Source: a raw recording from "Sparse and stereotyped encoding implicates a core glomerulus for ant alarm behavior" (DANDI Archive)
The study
The authors image odour-evoked calcium signals in the antennal lobe, the brain's first smell centre, of living clonal raider ants (Ooceraea biroi). They ask how alarm pheromones are represented across its glomeruli and how alike this is between individuals.

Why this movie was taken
It is one of many recordings in which ants were given alarm pheromones, general odorants or paraffin oil (negative control). Here a worker 98-104 days into adulthood received the alarm pheromone 6-methyl-5-hepten-2-one (12%) from 2.3 to 7.3 s. GCaMP6s in olfactory sensory neuron axons (ObirOrco-QF2, 15xQUAS-GCaMP6s) brightens as calcium rises. Two-photon imaging of the right lobe; up is lateral, right is anterior, though the picture may be rotated or mirrored. Left: fluorescence, dim planes brightened. Right: rise over the first two volumes, black 0% or less to white +174%; falls are not shown. 40 volumes, about 1.2 s apart, 0 to 47.18 s; 0.385 µm per pixel. Each frame is a maximum projection of 8 of 33 planes (15 µm apart, depths 35-140 µm), so depth is lost. Sideways shifts were corrected, bleaching was not; movement or depth drift can cause speckle, patches or bright edges at right.

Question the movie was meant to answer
Does calcium in the antennal lobe change around the odour pulse and, if so, where, when and for how long?

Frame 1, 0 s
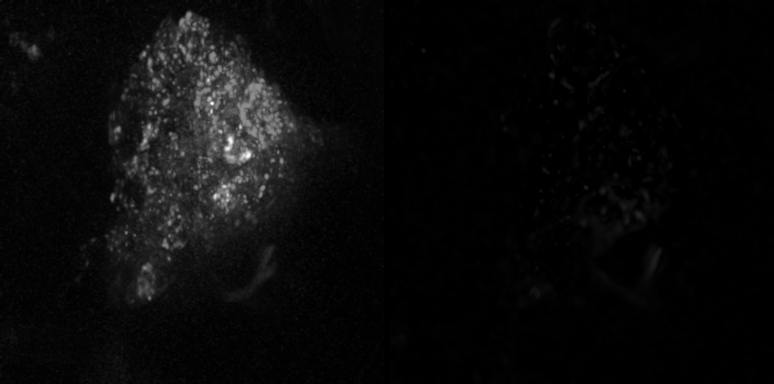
The antennal lobe is at rest, about two seconds before the odour arrives. Olfactory sensory neurons run from the antenna into this lobe, where their axon terminals meet projection neurons and local interneurons in glomeruli. In insects generally, neurons sharing an odorant receptor converge on the same glomerulus, and clonal raider ants have roughly 500 of these, so an odour's identity can be carried by which glomeruli become active. When an odorant opens the receptor–Orco cation channel, the neuron depolarises and fires. Spikes then open calcium channels in its terminals, driving transmitter release, and GCaMP6s reports that calcium. Only the Orco-expressing sensory axons carry the sensor here, so the signal is the lobe's input rather than its output.

The pulse of 6-methyl-5-hepten-2-one will test whether this alarm pheromone recruits a few glomeruli or many, and for how long.

The axons already outline the lobe as densely packed puncta and clumps, with a few especially bright terminals near its centre. That unevenness probably combines sensor expression, axon density and resting calcium, so it does not by itself mark activity. The change map is nearly dark, as it should be for a volume that belongs to its own baseline; its faint flecks and edges fit noise or slight movement, with no glomerulus-shaped rise.

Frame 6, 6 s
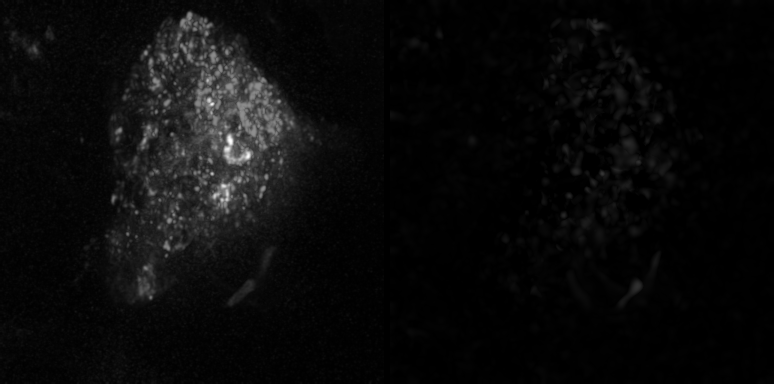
The antennal lobe shows no sustained calcium response yet, although the odour has been on for nearly four seconds. The sensory axon terminals keep almost the same brightness pattern, including the bright central ones, and rises are faint, scattered and in different places from one volume to the next.

The one candidate is a diffuse patch in the lower part of the lobe at about 4 s, during the pulse, but it has largely faded by 5 s. GCaMP6s loses its signal slowly, and receptor neurons usually keep firing while their odorant is present, so a driven glomerulus should have stayed bright longer. A strand outside the lobe flickers and shifts over the same volumes, so the brain is probably moving in depth and bringing different axons into focus.

The pheromone may still be reaching the antenna, or its glomeruli may be few, weakly driven or between the sampled planes. A lasting rise in the next volumes would favour delay.

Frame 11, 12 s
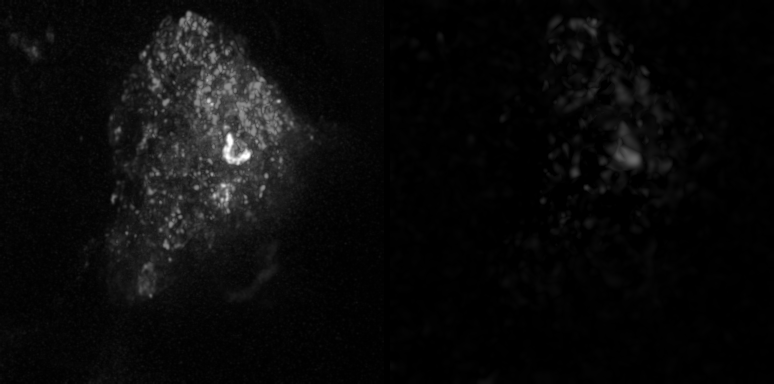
One small group of sensory axon terminals near the lobe's centre begins a local rise at about 8 s, just after the odour ends, and it is probably calcium. The curved bright terminals gain fluorescence steadily, to about 1.3 times baseline at 8 s and 1.6 times at 12 s, and keep their shape while the rest of the lobe shows only weak, scattered flecks. Receptor neurons whose terminals share one glomerulus would produce such a compact change.

The change map flickers over the same volumes: its patch nearly fades at 10 s and returns at 11 s. The terminals' own fluorescence does not fall at 10 s, so the map's gap is probably a small movement within the glomerulus rather than axons falling silent. The strand outside the lobe also shifts, but the pattern of surrounding puncta is no further from its starting state than it was during the pulse, which weakens a change of focus as the cause of the whole rise.

The start comes some 6 s after the valve opened. In similar ant recordings the peak response was measured about 4 to 9 s after it (PMC11265976), so this is late but not implausible. Slow delivery, lingering pheromone or a response to odour offset could explain it.

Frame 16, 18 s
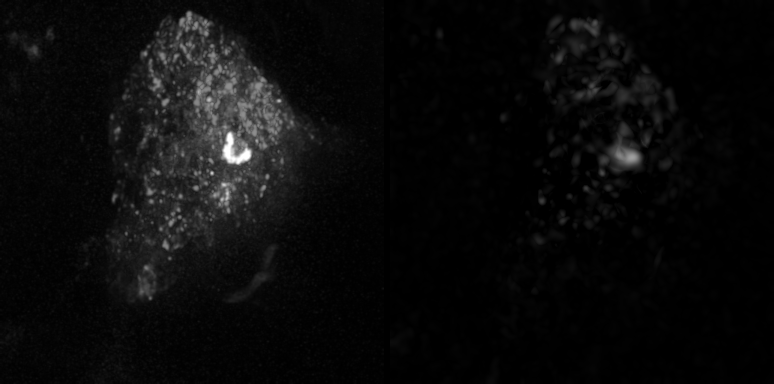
The terminals near the lobe's centre keep gaining calcium and then begin to level off, with fluorescence climbing from about 1.6 to 1.9 times baseline by 15 s and about 2 times at 18 s. The patch is present in every volume, in the same place and with nearly the same shape, and the curved terminals brighten along their whole length.

The strand outside the lobe flickers strongly at 13 and 17 s without the patch following. The pattern of surrounding puncta also stays close to its starting state until about 15 s, and no other glomerulus-sized area gains nearly as much, so a change of focus is now a weak explanation for the rise. Faint, patchy gains across the dense upper lobe may still be slight drift.

The level is held about 11 s after the odour ended. GCaMP6s typically decays within a few seconds, so these axons probably still receive input, from pheromone lingering around the antenna or from firing that outlasts it. Such courses are known elsewhere: in fly sensory axons, many odour responses began only after the odour or outlasted it (PMC5960692), though the example responses there were back to baseline within the 20 s recordings. No broad recruitment of glomeruli is evident.

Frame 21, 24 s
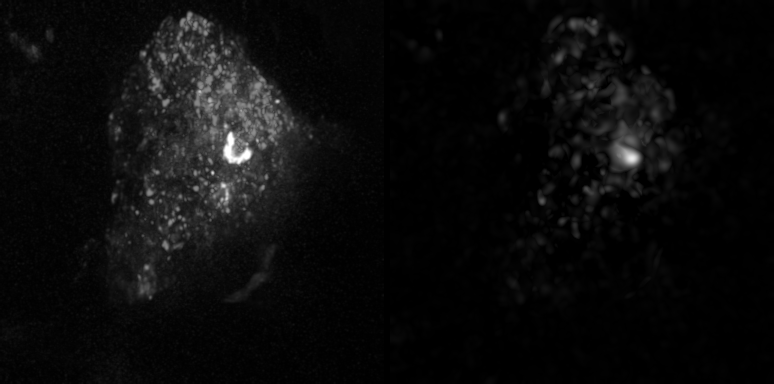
The central terminals have reached a plateau: their fluorescence holds at about twice baseline from 18 to 24 s, with no recovery almost 17 s after the odour ended. A steady level means calcium entry is roughly balancing its removal, so some input to these axons probably continues.

The change map tells a different story, and movement probably accounts for it. Its patch drops at 19 s and then climbs in steps to its highest level so far at 24 s, yet the terminals' overall fluorescence neither dips nor climbs with it. Because the map takes the largest relative rise in any plane, a small shift of bright axons into a plane that was dim at baseline can inflate it. The 19 s drop coincides with the strand outside the lobe brightening.

Slow depth drift is now becoming visible across the lobe: the pattern of puncta is moving away from its starting state, and faint rises strengthen in the upper lobe as streaks and edges rather than whole glomeruli. This drift follows most of the central rise, so it can explain the extra steps in the map better than the response itself.

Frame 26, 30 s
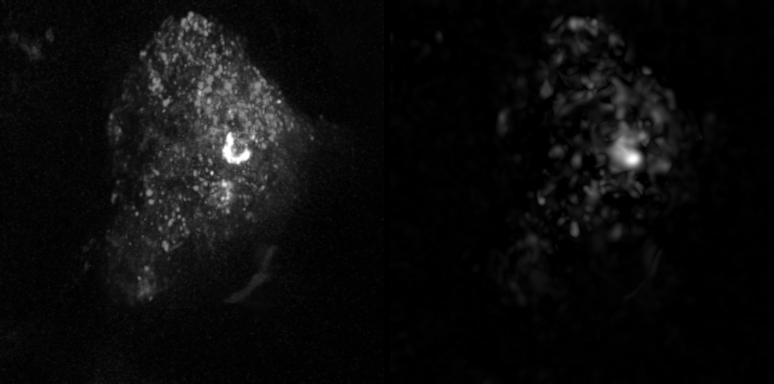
The central terminals stay at about twice their resting fluorescence almost 23 s after the odour ended, with no clear recovery, so calcium in these axons is probably being maintained long past the pulse. The change map sags and changes shape at 27 s and peaks at 28 s, but the terminals' overall fluorescence hardly varies across these volumes. The swing is therefore movement within the glomerulus rather than axons falling silent and firing again, which GCaMP6s could scarcely report so fast.

Two other signs show the brain moving in depth. At 29 s a streak crosses the lobe above the patch, about 30 µm long and spanning several glomeruli, and has largely gone by 30 s, too brief and too wide for one receptor type's axons. The weak rises in the upper lobe also recur around the same puncta, while the puncta pattern departs further from its starting state, as expected if the tissue is settling away from its baseline depth.

The size of the map's rise can no longer be trusted as a measure of calcium. The central glomerulus had already brightened before most of this drift, so its elevation is not easily explained by drift alone.

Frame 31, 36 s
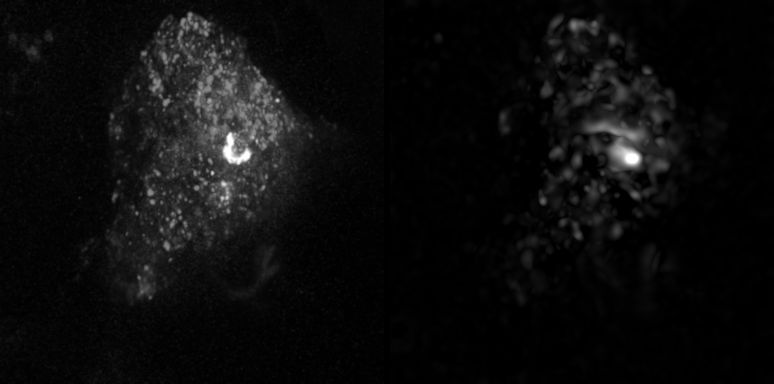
The central terminals remain on their plateau nearly 29 s after the odour ended, at close to twice resting fluorescence. The change map is much alike at 30, 33 and 35 s, with its strongest, broadest rise at 34 s. The terminals' overall fluorescence shows no matching burst, and the map's peak comes as the strand outside the lobe changes shape, so it fits a depth jump better than fresh firing.

The streak above the patch returns at 31, 34 and 36 s and weakens at 33 and 35 s. Coming back in the same place, it is probably a fixed structure, perhaps an axon bundle or glomerular border, moving in and out of the sampled planes. GCaMP6s is too slow to switch this fully between volumes.

The surrounding puncta now differ clearly from their starting pattern, so slow drift is real and may alter how bright the terminals look. It cannot easily account for the plateau itself, which was reached while those puncta still lay close to their starting pattern. Prolonged calcium in one glomerulus is the better reading, though its exact size at this stage is uncertain.

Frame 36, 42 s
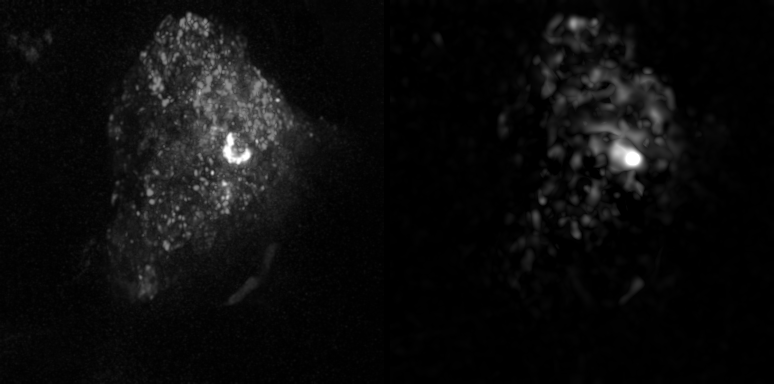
The central terminals remain raised about 35 s after the odour ended, at roughly 1.9 times resting fluorescence, slightly below their level before 30 s. That small loss could be the first sign of calcium recovery, but drift or bleaching could also cause it. Uncorrected bleaching would dim these axons, so it cannot explain why they stay bright. A receptor-neuron response this long needs continuing input, and nothing here identifies its source.

The change map weakens at 38 s, recovers at 39 s, eases again by 41 s, and is strong and broad at 42 s, while the terminals' fluorescence is nearly steady. The streak above the patch is strong at 38 s, much weaker at 40 s, back at 41 s and weaker at 42 s, and the strand outside the lobe also brightens at 38 and 41 s. Such linked changes in separate structures fit the brain shifting in depth, so the patch's short swings are probably mostly movement.

Elsewhere, faint rises recur around the same puncta, with no clear recruitment of further glomeruli.

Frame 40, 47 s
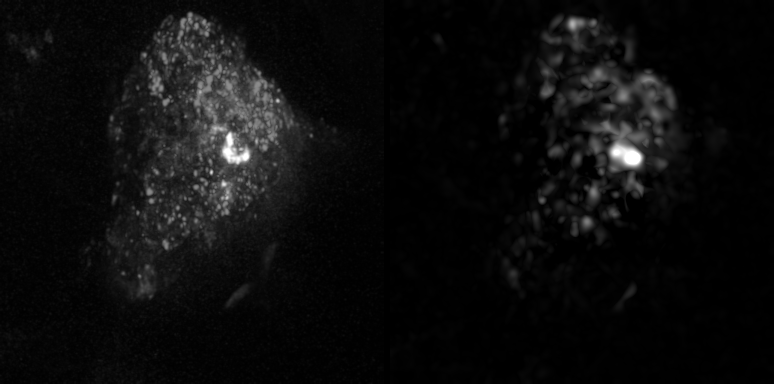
The recording ends with the central terminals still raised, about 40 s after the odour stopped, at roughly 1.8 to 1.9 times resting fluorescence. About a fifth of their peak gain has gone since 25 to 28 s, so recovery may have begun, although drift and bleaching could also take this much. In the change map they are strong at 44 s, weaken at 45 and 46 s, then rebound at 47 s with two peaks in the same glomerulus-sized patch, probably different parts of the curved terminals. Their overall fluorescence barely follows that rebound, which fits refocusing better than renewed firing.

The streak above the patch brightens with the strand outside the lobe at 45 s, and both fade at 46 s, again pointing to movement in depth.

Overall, the sensory axons show no clear response during the pulse and no broad recruitment. One glomerulus brightens from about 8 s, reaches a plateau near 18 s and never returns to baseline. Because most of its rise came before the surrounding tissue had drifted far, it is probably a prolonged calcium response. Paraffin-oil controls and a calcium-insensitive marker would be needed to prove this and tie it to the pheromone.

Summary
Olfactory sensory neurons carry odour information from the antenna into the antennal lobe. In insects generally, neurons sharing a receptor converge on one glomerulus, where calcium entering their terminals drives transmitter release. GCaMP6s reports that calcium here, so the movie follows the lobe's input.

The terminals were at rest at 0 s and showed no sustained rise during the pulse (2.3–7.3 s). One curved, glomerulus-sized group near the lobe's centre began to brighten at about 8 s, reached about 1.9 times its resting fluorescence by 15 s, and held a plateau near twice resting from 18 s. It had lost only about a fifth of that gain by 47 s. The surrounding puncta kept nearly their starting pattern while most of this rise took place, so it is probably calcium. From about 22 s the lobe drifted in depth, and the change map's further climb, its fast swings and the recurring streak above the terminals from 29 s are probably mostly movement. Elsewhere, rises were weak and scattered.

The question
The movie answers this largely. No sustained change is evident during the pulse, and no broad recruitment of glomeruli follows. Calcium probably rises in one central glomerulus, from about 8 s, just after the odour ends, and stays high for at least 38 s; its full duration is unknown. Another recording of this ant with the same pheromone shows apparently the same glomerulus rising at the same time. There it stays about half again as bright as at rest even in late volumes, when the tissue returns near its starting pattern. With 4-methyl-3-heptanol it did not rise, though it was already bright. Repetition supports a response to 6-methyl-5-hepten-2-one, but no paraffin-oil trial was compared, so air flow or later disturbance is not excluded. A sparse response fits other work, in which few of the ant's roughly 500 glomeruli respond to alarm pheromones (PMC11265976). Weak responses, falls and unsampled glomeruli could be missed.

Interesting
1. The central glomerulus responds late and for very long. This could mean lingering pheromone, firing that outlasts the odour, or sustained calcium within the terminals. Off and prolonged responses are common in fly sensory axons (PMC5960692), but this one lasts longer than the examples there. I am fairly confident of the calcium rise, not of its source. Paraffin-oil trials, longer recordings, an odour sensor at the antenna and recordings from the sensory neurons would test it.

2. Some areas dim or lose detail. A cluster just below the central terminals fades by roughly a fifth by 12 s, while a compact group above loses its outline with little loss of brightness. An area on the opposite side of the lobe loses about 40% by 25 s, beginning before the pheromone could act. It also dims by about 25 s in this ant's 4-methyl-3-heptanol recording, so drift or bleaching is more likely than inhibition there. For the cluster, inhibition remains possible; a map showing falls, with a reference marker, would separate these, and blocking GABA receptors could then test it.

3. The central terminals already outshine their neighbours before the odour. Their resting brightness relative to the lobe differs nearly twofold among three recordings of this ant, so fixed expression or axon density is unlikely to be the whole cause. Resting calcium left from earlier activity is possible, as is a different focal depth. A co-expressed calcium-insensitive marker would distinguish these, and silencing antennal input would test ongoing firing.

